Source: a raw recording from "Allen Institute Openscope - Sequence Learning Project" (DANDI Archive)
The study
Head-fixed mice on a running wheel passively watch three 2 s greyscale natural movie clips (A, B, C) while a multi-plane two-photon microscope images four visual cortical areas at two depths each. Random-order sessions precede and follow training with the fixed sequence A-B-C. The collection was made to ask whether cortical neurons come to predict a learned sequence, and whether this is common to several areas.

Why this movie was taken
One recording of many, not chosen for its content; it may be uneventful. Awake female mouse 703102 (143 days, Cux2-CreERT2;Camk2a-tTA;Ai93), four earlier training sessions on record, 2 min into a session, repeats 16-26 of 500. One plane of primary visual cortex (V1), 161 µm deep. GCaMP6f in upper-layer excitatory neurons brightens when a cell fires. Left: fluorescence, fixed contrast. Right: same field as dF/F against each pixel's median in this clip, black 0% to white +64%; flickering speckle is noise. 142 frames over 59.32 s (about 0.42 s apart), each averaging 4 raw frames; smoothed, motion-corrected; 1.2 µm pixels. Clips run back to back: C is on at 0 s; A starts at 0.8 s, B at 2.8, C at 4.8, repeating every 6 s. Recorded running speed is 0 throughout.

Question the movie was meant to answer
Which cells, if any, change fluorescence, when, and does this relate to particular clips or their order?

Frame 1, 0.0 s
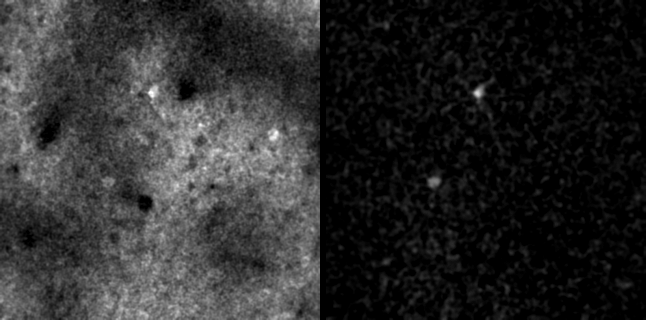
This is layer 2/3 of primary visual cortex in an awake, stationary mouse, where excitatory neurons sit in a dense felt of dendrites and axons. Spikes open voltage-gated calcium channels, and the incoming calcium brightens GCaMP6f within tens of milliseconds. The signal then fades over several hundred, so each flash marks recent firing. The diffuse glow is mostly neuropil. The large dark round or elongated gaps are probably blood vessels, and the broad dim bands probably shadows of vessels nearer the surface. In other recordings, upper-layer cells fire sparsely and selectively to natural movies. The repeated A-B-C sequence asks whether a cell responds to a clip's content or, after training, comes to anticipate what follows.

Clip C has been on for about 1.2 s, and almost the whole population is quiet. Two cells stand out above their own medians. One, beside a vessel, is strongly active, and thin processes rising with its soma suggest calcium in its dendrites too. The other, a rounder soma deeper in the field, is more weakly raised. A third cell is bright in raw fluorescence but not in dF/F, so it is near its usual level. One moment cannot tie either active cell to C; recurrence every 6 s would.

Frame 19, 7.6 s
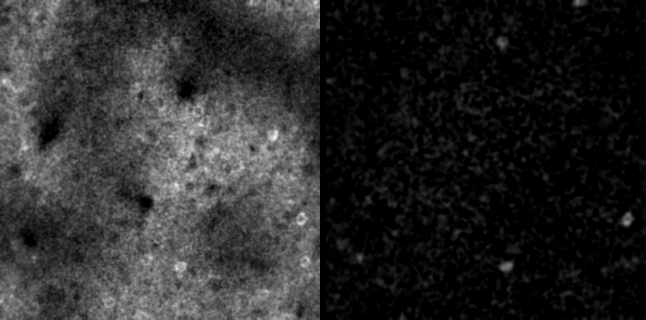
The cortex is handing activity between small sets of layer 2/3 cells while nearly all the others stay quiet, as sparse coding of a changing scene would produce. As A replaces C, a ring-shaped soma at the field's edge brightens within the first image of A (0.8 s), with a process visible, and is still strong 0.5 s into A, when another soma at the opposite edge joins it. A ring-shaped cell beside a vessel is active late in A. A different group, led by one soma near 3.8 s, fires in mid-B.

The first ring-shaped soma recurs: after going dark in B and C it is active again 0.8 s into the next A, though more weakly. That makes it a candidate A-responsive cell, on two repeats. Its opposite-edge partner does not return. Two small edge somata raised at 0.8 s also flare together at 6.7 s, again as C gives way to A, so the switch itself may recruit a set. A cell that was bright just after C began flickers up weakly in A, so it is not tied to one clip. Another began rising late in C and is brighter in A, which could be C-driven, anticipatory or spontaneous. Neither cell active at 0.0 s was evident at 6.3 s, nearly the same phase of C, weakening any C tie.

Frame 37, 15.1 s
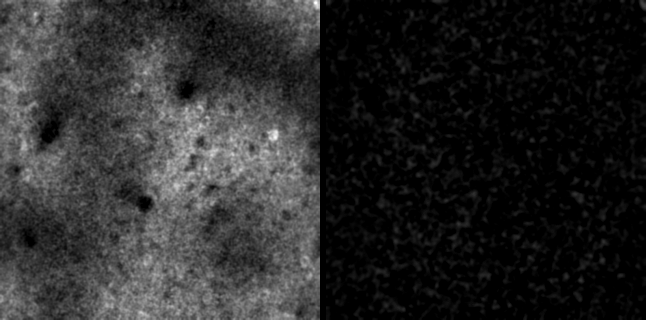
Layer 2/3 is now repeating part of its sequence, with different cells marking different moments of the 6 s cycle. The ring-shaped edge soma, dark through B and C, fires again at 13.0 s, about 0.2 s into A, and is still fading at 13.9 s. That makes three As in a row, which favours drive from A's content, although the timing alone cannot exclude learned expectation. Its opposite-edge partner from the first A returns only weakly at 13.0 s. A separate small soma fires at 8.0 s, 1.2 s into A, and more weakly at 13.9 s.

B and C bring repeats too. The soma that fired near 3.8 s, 1.0 s into B, fires again at 9.7 s along with the same companions. The vessel-side soma of 0.0 s, silent near 6.3 s, fires very strongly at 12.2-12.6 s, late in C, with its earlier rounder partner; its calcium is mostly gone by 13.5 s. That revives the C tie, though expectation of A fits as well. An edge soma that flared at 6.7 s does so again at 12.6 s, around the switch. The upper cell is active again 0.6 s into C, as it was just after C began at 5.0 s. Early B, at 15.1 s, finds nearly every cell at baseline, as sparse firing and GCaMP6f's fast decay would allow.

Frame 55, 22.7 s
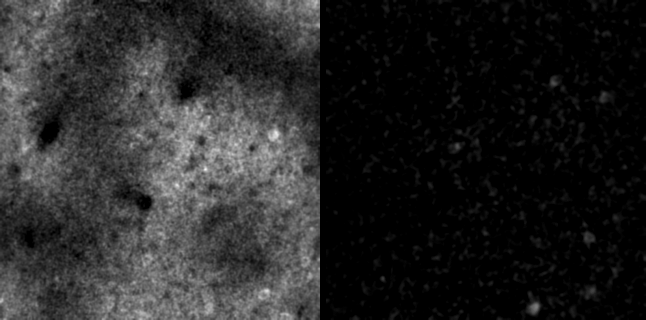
Layer 2/3 replays an ordered B ensemble. At 15.6 s, 0.8 s into B, the soma that fired at 3.8 and 9.7 s fires again with its companions. By 16.4 s others take over, including two that also fired near the ends of the first two Bs. The same succession returns in the next B: the first group at 21.5-21.9 s, the late group at 22.3 s, and only its fading traces now, 1.9 s into B. Four passes in the same order favour drive by successive scenes, each recruiting different cells, but a fixed sequence cannot exclude expectation of C from the late ones.

The ring-shaped edge soma is active at 18.9, 19.8 and 20.2 s, extending its A run to four. It brightens in the first image of A, so its drive starts at or near the switch. It is also weakly raised at 16.4 s, so it prefers A without being confined to it.

The vessel-side soma fires very strongly at 18.1-18.5 s, 1.3-1.7 s into C, and its glow at A's onset is the decay of that burst. This is its third late C out of four. A soma in the extreme corner also bursts at 17.7 s, in mid-C.

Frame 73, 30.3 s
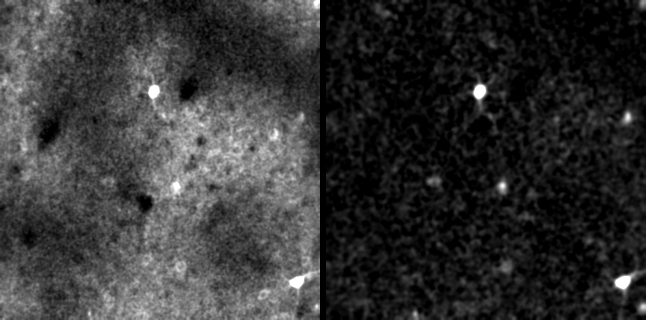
Layer 2/3 now shows firm recurrence in C as well as in A and B. At 24.0 s, 1.2 s into C, the soma beside a vessel and a ring-shaped soma near one corner are weakly active; 0.4 s later both fire very strongly, with the rounder partner. They are near baseline from mid-A through B, then fire as strongly at 30.3 s, 1.5 s into the next C, with calcium visible in their processes. The weak image at 24.0 s therefore caught a response building, not a weaker response. The corner soma also fired at 18.1-18.5 s and is distinct from the extreme-corner one of 17.7 s. Drive by C's content fits, but expectation of A, 0.5 s away, remains possible. The neuropil is about 4% up now, so a brief network or arousal change accompanies this response, but it is not needed to explain its size.

The edge A cell fires strongly at 24.8-25.2 s, its fifth A, and has gone by 26.5 s, 1.7 s into A, when a different soma beside it is active. The B ensemble returns in order: its first cells at 27.3-27.8 s, its late ones at 28.6 s. One upper cell spans mid-B into C, so it is not clip-specific.

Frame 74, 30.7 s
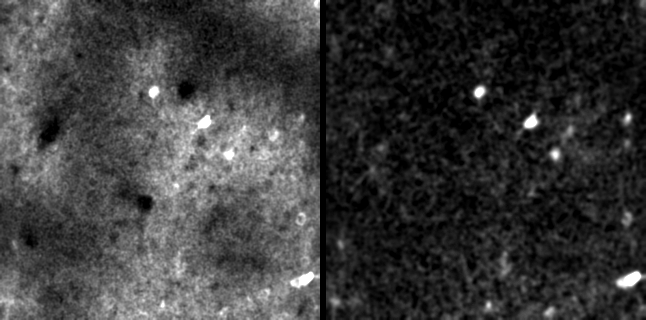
Layer 2/3 hands activity to new cells within 0.4 s as C reaches its last 0.1 s. Two somata at baseline at 30.3 s are now strongly active, one with a faint process rising alongside it. A rise this fast fits a short spike burst. Meanwhile the soma between the vessels falls back, and the vessel-adjacent C cell stays bright while its processes fade, as expected if firing has slowed and residual somatic calcium remains. In the corner, the bright patch now looks like two bodies, so a neighbour has joined the C-active soma, as it did at this handover one cycle ago (24.4-24.8 s).

The new pair could follow C's final scenes or anticipate A. Because each image averages about 0.4 s, A's very first response is not excluded. One of the pair was weakly raised at 0.4 s, late in an earlier C, but neither took part in the strong burst at 12.6 s, which came from the C cell and an edge soma. The edge A cell also rises weakly, to about 20% over its surroundings; its drive may begin at or before the switch. The diffuse neuropil signal is now about 7% up, so a broad rise in network input accompanies this handover.

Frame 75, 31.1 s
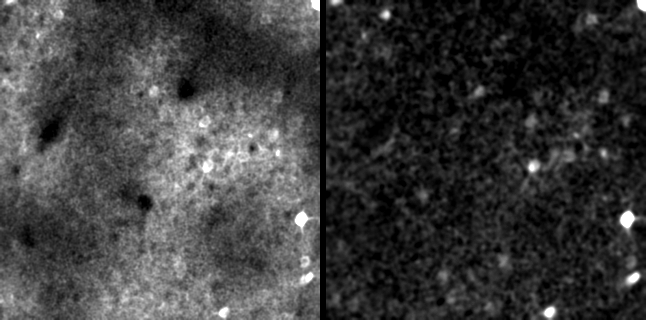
Layer 2/3 switches ensembles as A replaces C. About 0.3 s into A, the edge ring-shaped soma, only weakly raised at 30.7 s, fires strongly, and calcium now fills processes leaving it on several sides. It is the same cell as before, and has now responded in six As in a row. The weak rise before it could be anticipation, or A's first drive falling within that averaged image. Its main burst belongs to the start of A.

The pair that flared at the end of C is fading but not silent: one has fallen to about half and the other has lost less. GCaMP6f would do this after short bursts, or with some firing continuing into A, so the pair cannot be assigned to late C alone. In the corner, the C-active inner body fades while the neighbour that joined at 30.7 s stays bright.

Other somata join, including one with a faint process and strong ones at the field's margins. The diffuse neuropil signal also reaches its highest level so far, about 8% above its median, so a surge of network input probably recruits some of them along with A's opening scene. Their shared onset alone cannot separate the two.

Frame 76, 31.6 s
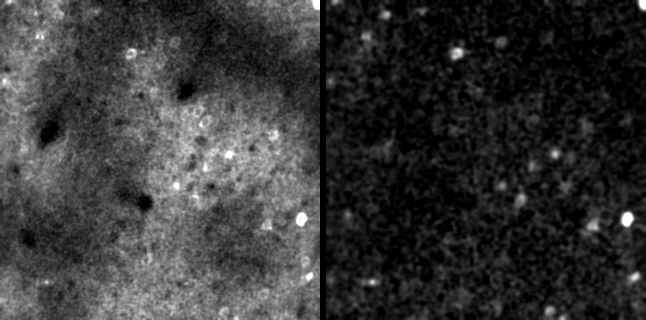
Layer 2/3 changes its active set again within clip A, so cells here appear to follow moments within a clip as well as the switch between clips. Now 0.8 s into A, the central soma with the faint process has dimmed by a third to a half and the one at the field's margin has dimmed sharply, as expected if each fired a short burst around A's opening. A ring-shaped upper soma rises from baseline, along with weaker somata between the vessels and near the A cell. One of them is a member of the pair from the end of C, brightening again, so it fires on both sides of the switch. The others probably respond to A's next scenes, although spontaneous firing is possible and each needs a repeat.

The edge A cell stays very bright while its processes fade. Its soma may still be firing, or may simply hold residual calcium longer than the thin processes, which clear calcium faster. In the corner, the C-active soma has largely faded. The body still bright 0.8 s after C ended is its neighbour, which switched on only at 30.7 s, so the C-active soma's preference for late C is not blurred.

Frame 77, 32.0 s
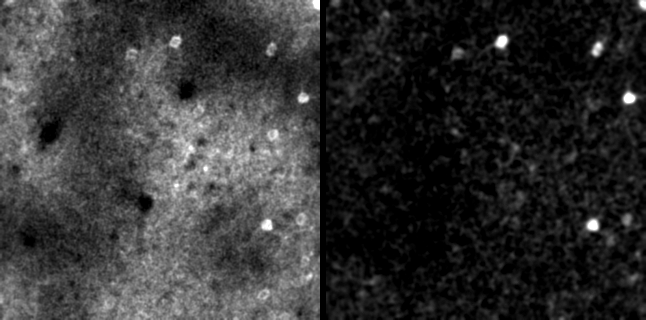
Layer 2/3 hands activity on again, 1.2 s into A, to four strongly firing somata scattered across the field. Two of them, an upper ring-shaped cell and one beside the edge A cell, were already weakly raised at 31.6 s, so their drive was building. The other two rise from near baseline within one image. One of these has two lobes in dF/F but an oval ring in raw fluorescence, so it is probably one cell with GCaMP6f excluded from its nucleus. Faint processes brighten beside two of the somata, as calcium entering dendrites would produce.

The A cell falls from very bright to a fainter ring, so its firing probably stopped near 31.6 s; this suggests tuning to A's first half rather than the whole clip. The earlier upper cell and the group between the vessels fade too, and the corner neighbour shrinks. Successive scenes probably recruit different cells. The two-lobed cell also fired 1.0-1.3 s into three earlier As (8.0, 19.8 and, faintly, 26.1 s), and the soma beside the A cell fired late in the previous A (26.5 s), so these two follow A. The upper cell usually fires just after C begins, and the fourth shows no comparable earlier burst.

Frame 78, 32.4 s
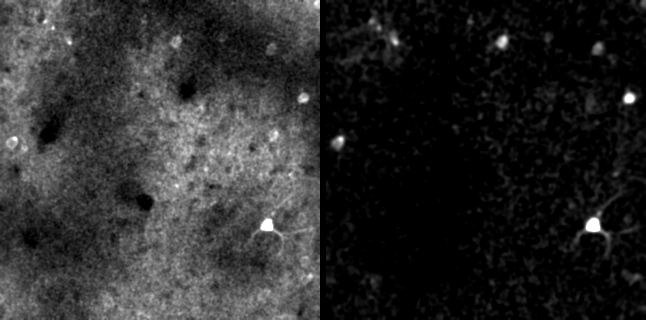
One layer 2/3 neuron, the soma beside the lateral-edge A candidate, is now firing much harder, 1.6 s into A, while its three co-active partners fade to differing degrees. It had been rising since 31.6 s. Calcium now outlines several dendrites curving and branching away from the soma, probably because a burst of spikes is propagating back into them and opening voltage-gated calcium channels. The diffuse neuropil signal does not rise with it across most of the field, which argues against a general arousal surge.

The partner with two lobes falls most, the upper ring-shaped cell partly, and the third stays bright, so their firing has probably slowed or stopped at different times. At the opposite edge a ring-shaped soma switches on from baseline. A smaller elongated spot also flares within a faintly raised patch of neuropil, and is perhaps a dendrite or the edge of an out-of-plane soma. Late-A drive or anticipation of B, 0.4 s away, could explain these rises; a single pass cannot separate them.

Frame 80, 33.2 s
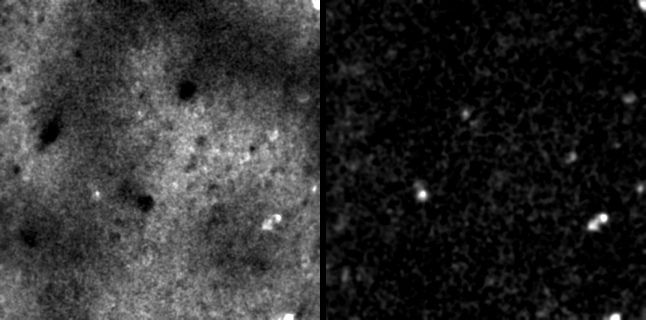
Layer 2/3 replaces its late-A set with a different small group as clip B takes over. The cell that fired hardest loses its dendritic calcium by 32.8 s while its soma stays bright, then dims by about a third by 33.2 s. This fits a burst that has ended, because thin dendrites have more membrane per volume and clear calcium sooner. A soma touching it rises to about 30% at the switch and to about 80% as the first cell fades, overtaking it, so this is a second neuron rather than spread of the first cell's signal.

Another soma flares at 32.8 s and has lost about half its signal 0.4 s later. That averaged image straddles the switch, so late-A drive, anticipation or B's first response all remain possible. By 0.4 s into B, a small soma near a vessel has strengthened from a faint start, and cells at the field's margin and a corner fire strongly. B's opening scenes may drive them, but each needs a repeat.

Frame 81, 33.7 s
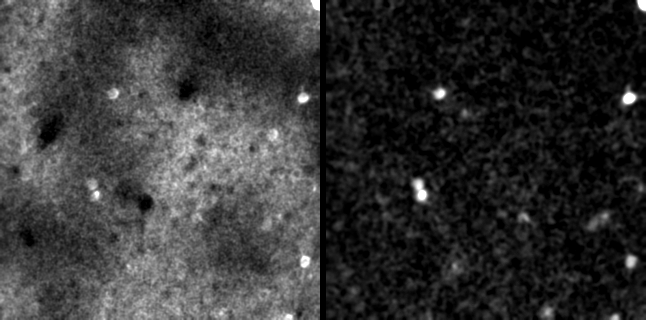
Layer 2/3 recruits a new group about 0.9 s into B while the cells left from the A-to-B switch fall silent. A ring-shaped soma in the field and another near its edge go from baseline to strong firing within one image. A third edge soma, weakly raised at 33.2 s, now fires strongly with a faint process rising beside it. It is one of the four cells that fired at 32.0 s, 1.2 s into A; it dimmed around the switch and has burst again, so it is not confined to one clip. For the other two, the shared timing suggests B's current scenes, though a chance coincidence needs a repeat to exclude. The soma that has led each earlier B ensemble is only faintly raised so far.

The small vessel-side cell strengthens further, and a ring-shaped body touching it, barely raised before, is now bright too. Its later rise and separate ring in raw fluorescence mark it as probably a second neuron.

The late-A cell and its neighbour both dim to about a third of their peaks, as calcium clears after firing stops. The margin cell weakens too, favouring brief early-B drive, but the corner cell remains very bright.

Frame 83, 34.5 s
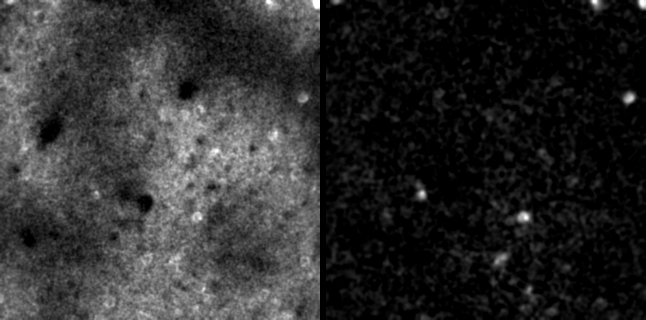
Layer 2/3 turns over its active set twice as B runs to 1.7 s, and the B ensemble appears again within it. The edge soma that switched on at 33.7 s is almost dark by 34.1 s, consistent with a brief burst. Several somata flare mainly at 34.1 s, 1.3 s into B. One is the soma that fired at this stage of every earlier B, here reaching about 40%; another, at the field's margin, was already weakly raised and had also fired as A opened. All are well down 0.4 s later, so their firing was probably brief too.

The upper ring-shaped cell lasts one image longer than the edge soma before fading. In the vessel-side pair, the ring-shaped partner fades well ahead of its neighbour, supporting two separate neurons.

By 34.5 s a ring-shaped soma has built up from a weak start and an opposite-margin soma switches on. Both sites also fired late in the first four Bs or five, so the late-B group has returned in part. Many of the cells around them are new to this B, however, so the repeated pattern rides on unusually widespread activity. Late-B drive or expectation of C, 0.3 s away, both fit. The corner cell stays very bright, so its activity is not brief.

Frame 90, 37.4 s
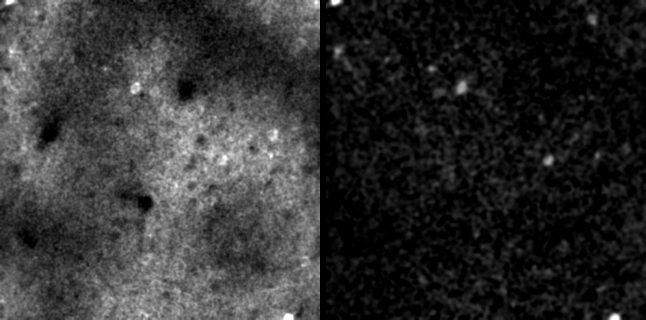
Layer 2/3 drops its late-B set as C begins, and a probable C cell now answers again. The deep ring-shaped soma and the opposite-margin soma are nearly dark by 34.9 s, suggesting brief late-B firing. The vessel-side pair instead trades dominance: the ring-shaped partner brightens at 34.9 s, its smaller neighbour peaks at 35.3 s, and both are faint by 36.2 s, so two neurons with separate drive fit best.

At 36.2 s, 1.4 s into C, an upper soma beside a vessel fires strongly, then falls almost to baseline 0.2 s into A. It is probably the C cell of 24.0 and 30.3 s, and without a broad neuropil rise this response needs no arousal surge. Two edge somata rise at 36.6 s, in late C; one persists into A, then fades.

By 37.4 s, a different ring-shaped cell near the C cell and a strong deep-margin corner soma are active. No lateral-edge ring matches the A candidate's earlier strong response, so its reliability now looks weaker.

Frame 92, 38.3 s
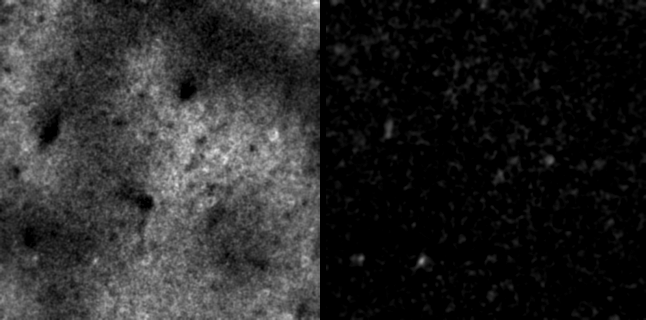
Layer 2/3 falls nearly quiet as A runs from 0.6 to 1.5 s. The ring-shaped cell near the C cell drops to baseline within one image, so its burst was brief. The strong corner somata dim over two images, as calcium clears after firing stops, and another soma keeps only a weak trace. Diffuse neuropil dF/F sinks slightly too, suggesting less local input overall.

Few cells replace them, but one of them keeps A's timing. A small soma below a vessel flares from baseline at 37.9 s, 1.1 s into A, and has faded to a faint trace 0.4 s later. It is the same soma that fired 1.0-1.2 s into three earlier As (8.0, 13.9 and 19.8 s), so it is a mid-A cell that responds in some repeats and skips others. Another soma then rises elsewhere, with a faint extension that may be a dendrite.

The four strong somata seen 1.2 s into the previous A, and the dendrite-filling burst at 1.6 s, have no clear counterpart at these phases. A's scenes therefore do not evoke those responses on every pass; trial-to-trial variability or a changed internal state probably contributes.

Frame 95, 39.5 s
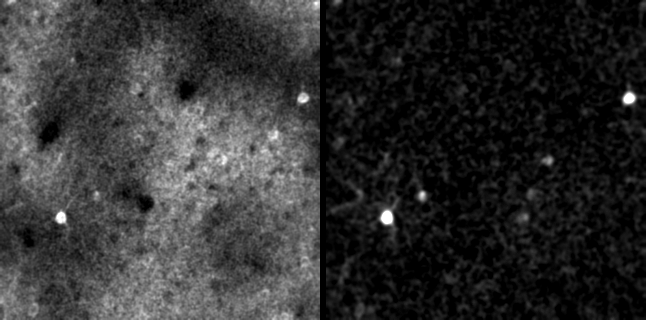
Layer 2/3 emerges from its lull abruptly, with two somata firing strongly 0.7 s into B. At 38.7 s, the end of A, almost every cell is at baseline except one strong soma at the field's extreme corner, which fades after the switch. At 0.3 s into B only an upper ring-shaped soma beside a vessel and a small edge soma rise weakly; the edge soma has done so early in several previous Bs.

By 39.5 s two somata have gone from baseline to very bright within a single image, and a smaller soma near a vessel joins more modestly. One of the two is the soma that has fired in every B so far, now in its seventh and strongest, at more than double its baseline. Thin processes brighten along with it, probably because a spike burst has opened calcium channels in its dendrites; a separate curved process could belong to it or to an out-of-plane neuron. Its partner at the edge is the cell that burst 0.9 s into the previous B and, before that, in A. Diffuse neuropil dF/F also lifts slightly, suggesting returning network input.

B's scenes are the likely drive of the first cell. A more excitable state could add to its size and explain the second, less consistent cell.

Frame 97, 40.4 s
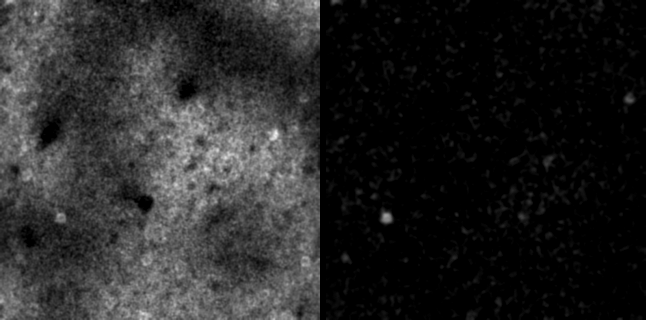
Layer 2/3 sinks back towards silence as B runs from 0.7 to 1.6 s, so the shared burst was brief. The thin processes and the small vessel-side soma are near baseline by 40.0 s, while the B soma is still very bright and the edge soma has lost about 40%. By 40.4 s the B soma is modest and the edge one faint. This order fits firing that stopped soon after 39.5 s: thin dendrites clear calcium fastest, and the B soma, probably carrying the largest load, takes longest to recover. Diffuse neuropil dF/F falls below its level at 39.5 s, suggesting the return of network input did not last.

The succession within B is kept only in part. The soma that regularly follows the B cell is active at 39.5-40.0 s, at about 30%, and faint by 40.4 s. The later group that fired together at 16.4 s is missing at this phase. B's scenes therefore do not evoke every member on every pass, nor does any expectation of C, 0.4 s away; fluctuating cortical state or adaptation could contribute.

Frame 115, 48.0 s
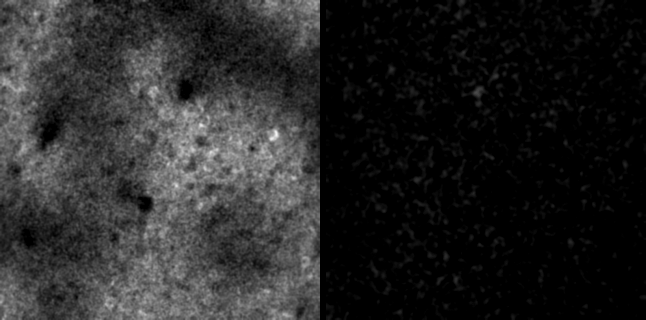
One layer 2/3 neuron is now established as a B cell. The soma that fired at 39.5 s is dark in C and A, then fires at the same site at 45.4-45.9 s, 0.6-1.1 s into B, reaching more than twice its baseline, and is almost back to baseline 0.9 s after its peak. This is its eighth B of eight. Its edge partner at 39.5 s does not return, so that pairing was loose, but the soma that usually follows it does, at 45.9 s. B's early scenes are the likely drive, although a fixed order cannot exclude expectation.

The C cell and its rounder partner fire at 42.1-42.5 s, late in C. As A takes over at 42.9 s, two somata at opposite edges fire and are dark by 44.2 s. One is the edge soma that has flared around several earlier C-to-A switches; the other accompanied the A cell at 1.3 s. The A cell itself, missing from the previous A, returns weakly at 43.8 s, together with the small mid-A soma. Late B again recruits little of its usual group.

The C cell is weakly raised now, 1.2 s into C, as it was at the start of its response at 24.0 s.

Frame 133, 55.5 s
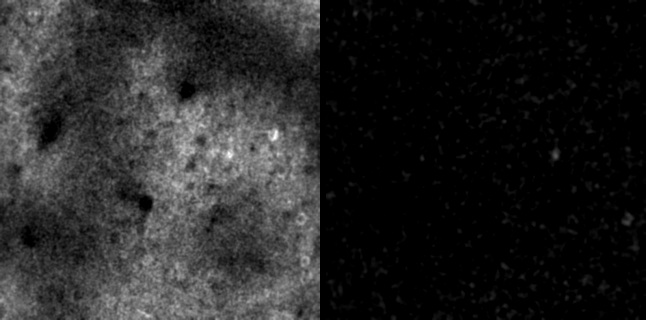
Layer 2/3 gives strong evidence for a C-locked and a B-locked cell. The vessel-side C cell, weakly raised at 48.0 s, fires very strongly at 48.4 s, 1.6 s into C, with processes rising beside it. It is dark through most of A, B and early C, then fires very strongly again at 54.3 s, 1.5 s into C, with its rounder partner, and is dark 0.7 s into A. It has now fired late in nine of ten Cs. The weak images near 1.2 s catch its rise, so a late scene in C probably drives it, although expectation of A remains possible.

The B cell fires again at 51.7-52.2 s, 0.9-1.4 s into B, at the same site and with its usual follower; both are dark by 53.0 s. That is nine Bs in a row.

A recruits only modest activity. Edge somata flare together around both C-to-A switches (48.8 and 54.7 s), repeating a set seen at earlier switches, and the two-lobed mid-A cell returns at 50.1 s. The A cell gives no clear response in the first of these As, and only a faint rise at 55.5 s. Its response has weakened greatly since its six strong As, while the timing of other cells has held.

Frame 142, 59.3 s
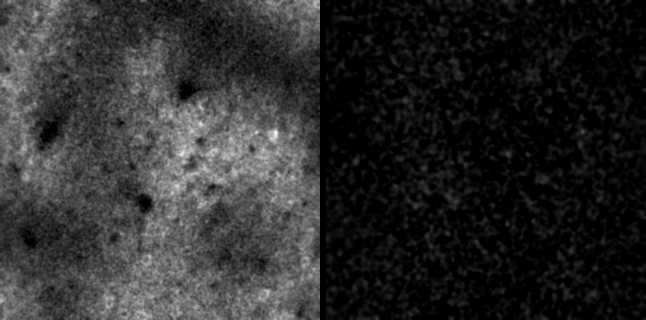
Layer 2/3 ends the clip with sparse, brief firing that still keeps the order of the cycle. At 56.0 s, 1.2 s into A, the small mid-A soma fires clearly and the two-lobed cell joins; the A cell reaches only about 20%, a fraction of its early responses. All fade before a quiet A-to-B switch.

By 0.4 s into B a central soma and a fainter one near the opposite edge are modestly active. The B cell then fires at 57.6 s, 0.8 s into B, so it has answered all ten Bs of this clip, though its response is now less than half that of the previous three. At 1.3 s into B a soma near one corner fires strongly, and at 58.5 s two of the regular late-B somata return. Nearly all are close to baseline 0.1 s into C, so these bursts were short.

Early C is quiet, consistent with the C cell's later timing; the clip ends before its 1.4 s phase. Fewer somata respond now than in the first half minute, while those that do keep their phase. This suggests that cortical state or adaptation has lowered response gain without disturbing timing. Content drive remains the simplest account, while learned prediction stays untested by a fixed order alone.

